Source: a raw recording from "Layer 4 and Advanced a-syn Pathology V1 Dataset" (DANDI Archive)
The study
Alpha-synuclein preformed fibrils, which seed Lewy-like aggregates, were injected into mouse primary visual cortex (V1), and neuronal calcium was imaged there in vivo months later. The file does not say whether this mouse received fibrils or was a control.

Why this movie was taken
It is one of many runs following V1 activity at an advanced stage, here 13 months after injection in live Thy1-jRGECO1a mouse 1232. Two-photon imaging of jRGECO1a, a red calcium indicator in excitatory neurons, which brightens when they fire and does not label aggregates. The run is labelled DG, read as drifting gratings; stimulus times are not stored. Left: fluorescence. Right: rise above each pixel's 30th percentile in this clip, 0% (black) to +22% (white), dim pixels damped; fine speckle is noise, embossed edges are tissue motion. The clip covers 59.6 s of a longer run (raw frames 320-919 of 1500, 10 per second, 4 averaged per frame, about 0.4 s apart), then smoothed in time and space. Frames were rigidly aligned (shifts up to 9 px); bleaching was not corrected. Scale not recorded; the view may be rotated or mirrored.

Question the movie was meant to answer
What calcium activity, if any, do V1 excitatory neurons show during a visual stimulation run at this late stage, and where and when?

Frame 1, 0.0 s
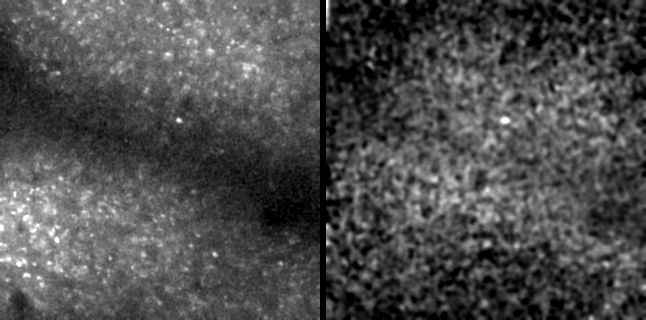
In this patch of mouse primary visual cortex, excitatory neurons carry jRGECO1a, whose fluorescence rises when spikes open voltage-gated channels and calcium enters. Many small bright profiles, densest beside one edge of the field, are probably cell bodies and cross-cut processes set in a haze of neuropil, the mesh of dendrites and axons. The dark band between the two labelled territories is probably the shadow of a surface blood vessel, which absorbs light, rather than tissue that has lost its neurons.

In healthy V1, drifting gratings drive subsets of neurons tuned to orientation and direction, while running and arousal change how strongly they respond. Seeded alpha-synuclein could disturb this by harming synapses or excitability, but this animal's treatment is unknown and aggregates are unlabelled, so the run can show only who fires and when.

One compact structure at the edge of the shaded band stands out, bright in fluorescence and at or above the top of the 22% scale. It could be an active small soma or process. However, it may simply lie better in focus now than in most of the clip, and in Thy1-jRGECO1a mice some indicator collects in lysosomes, adding background fluorescence (PMC6181368), so brightness alone does not show firing. The faint, broad elevation around it could be weak neuropil activity, but slight bleaching or a focus shift could also produce it, so later frames must decide.

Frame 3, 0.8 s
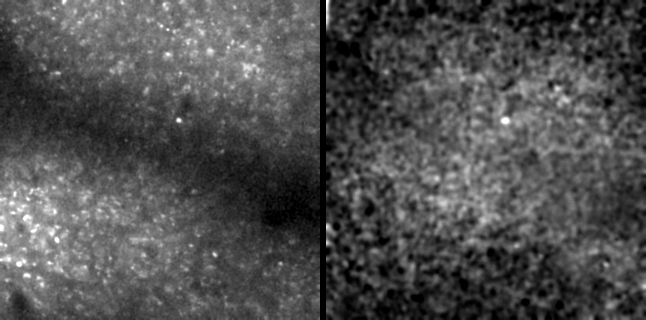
The compact structure in the vessel shadow keeps a steady raised signal for the whole 0.8 s, while no other neuron clearly joins it. Its fluorescence above the surrounding tissue changes by only about 2%, with no rise or decay. In V1 of Thy1-jRGECO1a mice, visual responses fall by half within 0.11 to 0.18 s (PMC6181368), so the signal is not the tail of a single spike. Steady firing or a lasting calcium load would fit. So would a small bright object, such as indicator held in a lysosome, sitting in focus, and a level this flat does not favour firing.

The surrounding neuropil stays weakly elevated, with no wave or sharp onset. The specks that differ between frames are no larger than the flicker, and a few paired light and dark edges fit slight tissue motion. So there is no sign yet of a coordinated population response, though without stimulus times I cannot tell whether a grating was on screen.

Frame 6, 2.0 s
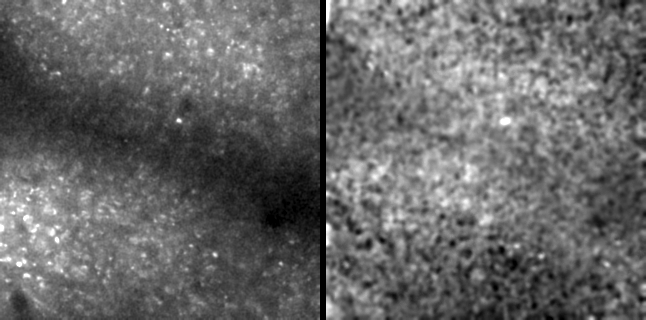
The neuropil over the whole patch brightens together by about 5%, probably because many dendrites and axons gain calcium within about a second. The rise spreads across both labelled territories and the vessel shadow, climbs from 0.8 to 1.6 s and levels off by 2.0 s. It is largest along the upper edge, about 8%, and less than half that in the lowest part of the field, with the timing equal to within a frame. Bleaching can only dim the indicator, so it cannot explain this rise.

A shared drive, such as a grating or a change in arousal, could produce such a diffuse signal, because neuropil pools many weakly active processes. The profiles stay equally sharp and in place, so a focus shift is unlikely. Light from a stimulus screen reaching the detector remains possible. Few distinct cell bodies stand out. Two small specks near the vessel shadow persist through 1.6 and 2.0 s, but could be noise.

The compact structure stays saturated throughout and gains nothing beyond the tissue around it, so its signal began before the neuropil rise and is not part of it.

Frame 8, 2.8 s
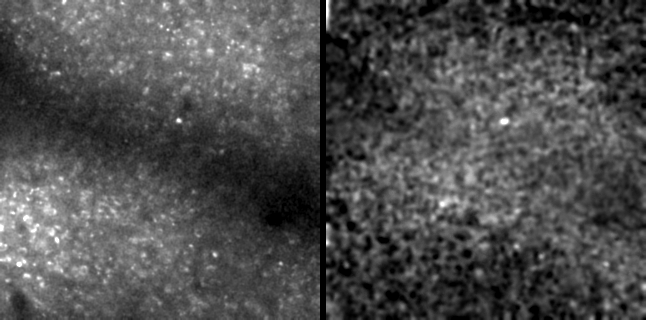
The shared neuropil signal now subsides: the rise that built from 0.8 to 1.6 s fades through 2.4 s and is back near its starting level by 2.8 s. If it was calcium, the common input has ended or weakened, and the dendrites and axons are pumping calcium out as it leaves jRGECO1a. A rise and fall over about two seconds would fit a brief stimulus or arousal event, but one cycle without stimulus times cannot tell these apart.

The fall looks uneven because the tissue along the upper and left margins swung furthest, while the centre keeps the mild elevation it already had before the rise. That leftover is therefore a slow background rather than cells still responding. The profiles stay sharp and in place through the rise and fall, which argues against tissue movement as their cause.

The compact structure stays saturated as the neuropil fades, further separating it from the shared signal. A small speck in the lower territory stands out at 2.8 s, but is too brief to call a responding neuron.

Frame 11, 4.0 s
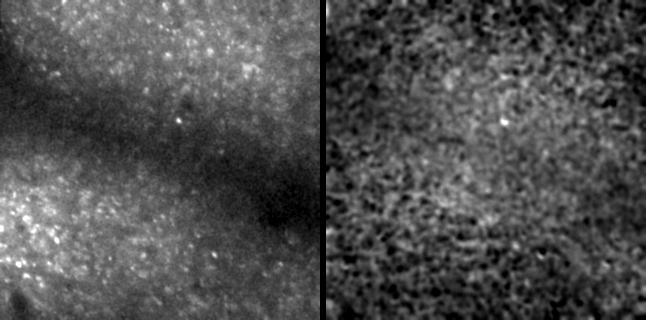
The neuropil stays near the low level it reached as the shared rise faded, with a mild elevation left in the centre and no second population response. If the earlier rise was calcium, the dendrites and axons have mostly cleared it and no strong new common drive has arrived.

The tissue itself moves slightly around 3.6 s. Profiles in both territories lose about a tenth of their sharpness together and begin to recover by 4.0 s, which fits a small focus shift rather than many neurons falling silent at once. The field brightens by less than 1% as this happens, so a movement of this size adds little to the neuropil signal and does not explain the earlier 5% rise, when the profiles stayed sharp.

The compact structure loses part of its signal at the same moment, its raised area becoming smaller and crescent-like from 3.6 s. The lower-territory speck persists at 3.2 s, then fades during the same blur. Both changes are therefore better explained by displacement than by calcium decay. Faint spots above the compact structure also appear around the shift, so I would not call them responding neurons.

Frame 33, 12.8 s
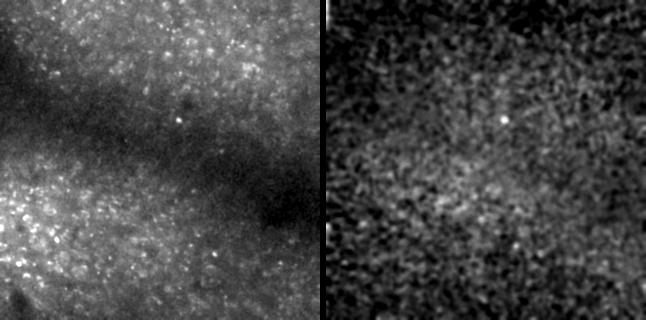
The neuropil goes through two more shared rises, peaking near 5.9 and 9.8 s, each gone within about two seconds. With the first peak near 1.7 s, they come about 4 s apart and are nearly equal, about 5% each. Such even timing suits a repeating stimulus better than chance changes in arousal. A common drive reaching many dendrites and axons at once would fit, with calcium cleared over about a second. Drifting gratings evoke coherent neuropil responses that are more reliable than those of nearby cells in healthy V1 (PMC5519560). However, few somata stand out, stimulus times are missing, and screen light could keep the same beat.

The profiles in the lower territory are sharp again by 4.4 s, some ring-like, as expected for somata with indicator-poor nuclei. They soften briefly near 6.8 and 10.4 s, as each rise is already fading, so movement does not drive the rhythm.

The compact structure stays bright throughout. It dims and turns crescent-like during the softening at 10.4 to 10.8 s and is round and bright again by 12.0 s, so its changes follow tissue position rather than firing.

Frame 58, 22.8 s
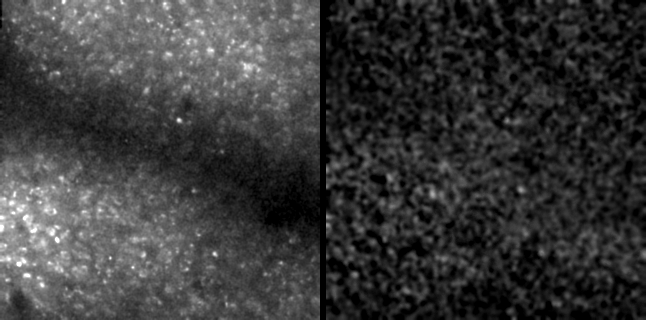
The neuropil keeps its beat, rising near 13.9, 17.6 and 21.9 s, about 4 s after one another. The rises at 13.9 and 21.9 s are 4 to 5% and clear within about a second. The middle one is slower and weaker, and follows a tissue movement. Each fall takes a second or less, which jRGECO1a can follow, because its visual responses in Thy1 mice decay by half in 0.11 to 0.18 s (PMC6181368). Slight streaking near 20.4 to 20.8 s precedes the last rise, while the profiles stay sharp through its peak. No set of somata clearly brightens, so a grating-tuned response is still not evident.

The compact structure loses about 30% of its signal above the surrounding tissue between 14.4 and 15.6 s and recovers only partly. The brain moves in those same frames: profiles across the field blur, and when they sharpen again many are brighter and about as many dimmer. The focal plane has probably changed slightly. This loss therefore reads as displacement, and the structure's earlier steady signal cannot be taken as prolonged firing.

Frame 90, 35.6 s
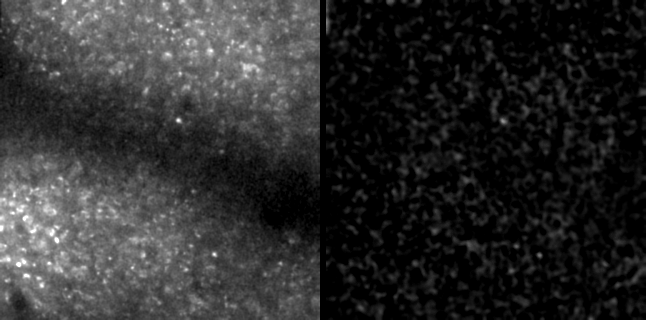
The neuropil goes through three more shared rises, peaking near 25.9, 29.8 and 33.8 s and clearing in one to two seconds. Each is about 3.5 to 4.5%, a little weaker than at the start, on a baseline that keeps sinking, probably through bleaching. The spacing is still 4 s, and the profiles stay sharp and in place through the last two, so tissue movement is not the source. Common input followed by calcium clearance would fit. The rises extend into the vessel shadow and pick out no somata, which suggests pooled, out-of-focus neuropil rather than a tuned subset answering a grating. Screen light on the same cycle could add to them.

The compact structure drifts slowly, from dim at 23 to 24 s to a modest peak near 29.6 s, then lower again by 35 s, without following each neuropil beat. A change over several seconds in such a small bright object fits gradual drift through the focal plane at least as well as renewed firing. A small bright profile in the lower territory also stays faintly raised for part of this time, which keeps drift plausible.

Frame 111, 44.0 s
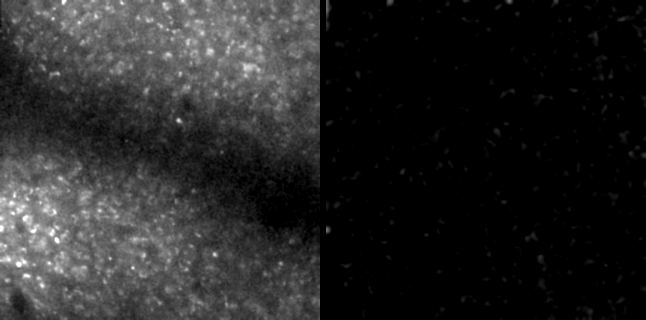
The animal probably moves just before the largest neuropil rise of this stretch. From 36.0 to 37.2 s the profiles smear by about a quarter, the strongest blur so far, and the field brightens by 5% to a peak near 37.6 s. The 4 s beat was due then, so shared input, possible arousal and displacement are mixed here. In other mice, locomotion increases V1 pyramidal responses to visual stimuli (PMC5030095), but no behaviour is recorded here.

A cluster of profiles in the lower territory stays brighter than the rest of the field from about 37 to 40 s, outlasting the neuropil peak. They could be somata that fired around the movement. However, the cluster also looks crisper than before and many other profiles end brighter or dimmer, so a new focal plane is at least as likely. The weak elevation at 40.0 s is the tail of this event.

The next beat, at 41.6 to 42.0 s, is smaller, about 3%, and clears by 42.8 s.

The compact structure drops by about 40% as the tissue smears at 36.0 to 36.8 s, regains only part of that and stays near its clip baseline. As with its earlier loss, movement explains this better than the end of firing. The empty map at 44.0 s partly reflects the sinking baseline, so it does not show silent neuropil.

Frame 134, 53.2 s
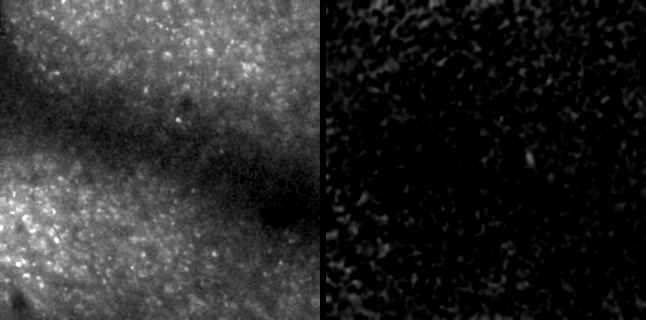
A structure deep in the vessel shadow probably has a calcium rise of its own, the best single-cell candidate so far. It emerges after 49.2 s, climbs over about 1.5 s to a peak near 50.8 s, roughly a quarter above its surroundings, and stays raised to 53.2 s. It is nearly twice as wide as the compact structure, so it could be a soma. Other profiles stay sharp and reshuffle no more than in quiet stretches as it appears, which argues against a field-wide focus shift. Repeated firing would fit, though a slow local displacement is not excluded. It starts within a neuropil rise but far outlasts it. The compact structure, elsewhere in the shadow, stays near baseline.

The neuropil rises on its 4 s beat near 45.7 and 49.8 s, by about 4% and 2.4%. The weaker beat leaves few marks because the baseline has sunk below the display's floor, but the rhythm has not stopped. Another rise begins at 53.2 s, on schedule, and coincides with smeared profiles, so tissue movement contributes. No group of somata joins it, leaving a grating response undemonstrated.

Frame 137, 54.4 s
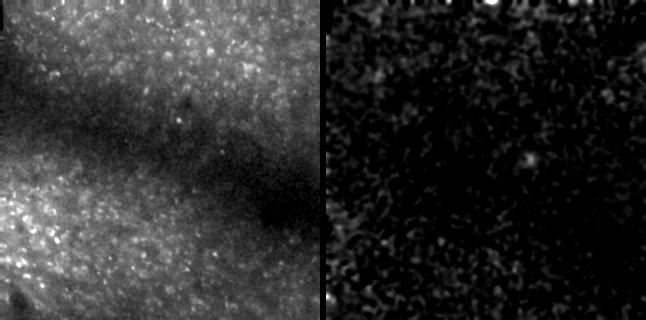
The neuropil reaches the peak of the shared rise that was only starting at 53.2 s. Both territories brighten strongly at 53.6 s, stay raised at 54.0 s and have partly cleared by 54.4 s. This peak arrives on the 4 s beat, but at 5.6% it is about twice the one before it, so something was added. The brain also shifted: alignment leaves blank or streaked margins, the profiles blur by about a fifth, and paired light and dark edges surround them at 53.6 s. The animal probably moved. In other mice, locomotion increases V1 pyramidal responses to visual stimuli (PMC5030095), so regular drive, arousal and displacement may be mixed here.

The small structure in the vessel shadow changes from elongated to rounder and slightly brighter by 54.0 s, and holds as the neuropil fades. This supports a separate, sustained local signal, although its shape follows the shift. Two small spots in the lower territory also outlast the neuropil peak at 54.0 to 54.4 s. They could be active somata or processes, but displacement could produce them too.

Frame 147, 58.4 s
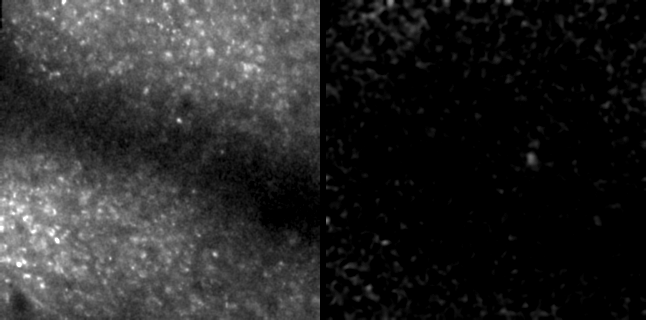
The neuropil finishes clearing the large shared rise more slowly than usual: most of it is gone by 55.2 s, and it reaches its floor by 56.4 s. A weaker rise of under 4% then peaks near 57.8 s, on the same 4 s beat, and is already fading at 58.4 s. It shows most toward the outer parts of both territories, because the centre has lost the most baseline and barely reaches the display's floor. The profiles stay sharp during this rise and soften only as it ends, so a sideways shift is less likely. A regular common input would fit, though screen light on the same cycle remains possible.

The structure in the vessel shadow stays raised in every frame, weakening as the neuropil clears and recovering slightly by 58.4 s. It has been raised for about 8 s, far longer than jRGECO1a takes to decay after a visual response in other Thy1 mice (PMC6181368). Repeated firing or a lasting calcium load would fit, but so would slow displacement. The two lower-territory spots fade to near the noise by 55.2 s, so they probably were not sustained responders. No tuned group of somata appears.

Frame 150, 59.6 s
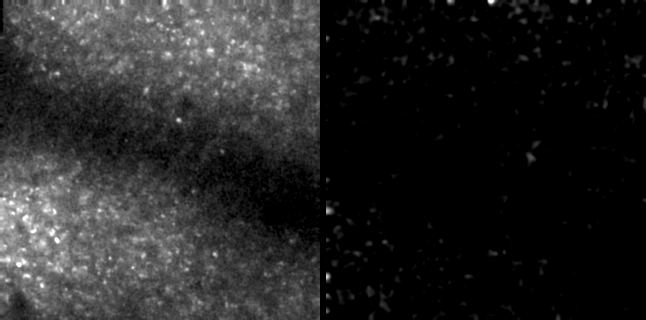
The neuropil finishes clearing the weak shared rise: the faint elevation left in the outer parts of both territories is mostly gone by 58.8 s and at the floor by 59.2 s. If it was calcium, the common input was small and dendrites and axons extruded it within about a second. Scattered specks at 59.6 s come with grainier fluorescence throughout the field, so they are probably noise rather than neurons starting to fire.

The structure in the vessel shadow looks smaller as the tissue around it dims, but its excess over that tissue holds steady. Its signal has therefore not clearly decayed by the end, which fits continued firing, a lasting calcium load or a stable new position.

Over the clip, the best-supported pattern is a neuropil rise every 4 s, some mixed with movement, plus one local signal in the shadow that appeared without a field-wide shift. The compact structure's losses followed movement instead. No tuned group of somata was evident. That does not show that V1 was unresponsive, or that synuclein pathology silenced it, because stimulus times, treatment and a comparison animal are missing.

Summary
Excitatory neurons in this V1 patch brighten when spikes let calcium into jRGECO1a-labelled somata, dendrites and axons. The diffuse neuropil, rather than any set of somata, carries the main signal. It rises together across both territories and the vessel shadow every 4.0 s, fifteen times in the clip, from 1.7 to 57.8 s, and falls within one to two seconds. The rises are about 5% early and 2.4 to 4% in late beats without strong movement. Most occur while the profiles stay sharp, so movement does not make the rhythm, but it adds to the rises near 37.6 and 53.6 s and distorts the one near 17.6 s.

The fluorescence floor sinks by about 10%, most in the centre, probably from bleaching plus drift. This makes late beats look weaker on the map than they are.

Two shadow structures behave differently. The compact one loses its raised signal in two steps, at 14.4–15.6 and 36.0–36.8 s, each during a tissue movement, so displacement is the better explanation. The second, wider one rises from 49.2 to 50.8 s without a field-wide shift and stays raised to the end.

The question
Partly answered. The field rises every 4 s throughout the run, most likely because of the visual stimulus sequence. The same 4 s rhythm dominates another grating run of this mouse and is the strongest rhythm in one of another mouse (1127). It is absent from this mouse's spontaneous run two months earlier and not evident in a grating run of a third mouse (1215). How much is neural is less certain. Screen light leaking evenly into the detector could supply up to about two-fifths of the rise here, and more in the companion run. The rest grows with tissue brightness and varies across the field, as neuropil calcium would. No profile follows the rhythm clearly beyond its surroundings, and no orientation-tuned group is evident. The best local event is the shadow structure at 49.2–59.6 s. Without treatment identity or a matched control, the movie says nothing about synuclein's effect.

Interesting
1. The neuropil beats every 4 s without obvious soma recruitment. In healthy V1, neuropil answers gratings more reliably than nearby cells (PMC5519560), so weak, pooled input would fit. Bright profiles may also respond poorly because jRGECO1a collects in lysosomes in these mice (PMC6181368). I am confident of the rhythm, less of its cause. Test: align to stimulus times, compare gratings with blank screens, and record with the laser off to measure light leak.

2. A lower-territory spot that pulses early with the neuropil dims at about 15 s, in the same movement that dims the compact structure, while other profiles brighten. A changed focal plane explains this better than the end of firing. A lower-territory cluster that is brighter and crisper at 37–40 s has the same ambiguity. Confidence is moderate. Test: image small volumes with a calcium-insensitive reference fluorophore.

3. The second shadow structure ramps up over about 1.5 s and holds for about 9 s, to the end of the clip. Repeated firing or slow calcium clearance could explain this, as could local displacement. Confidence is low to moderate. Test: record longer with volume imaging, then stain the same site for phosphorylated synuclein.

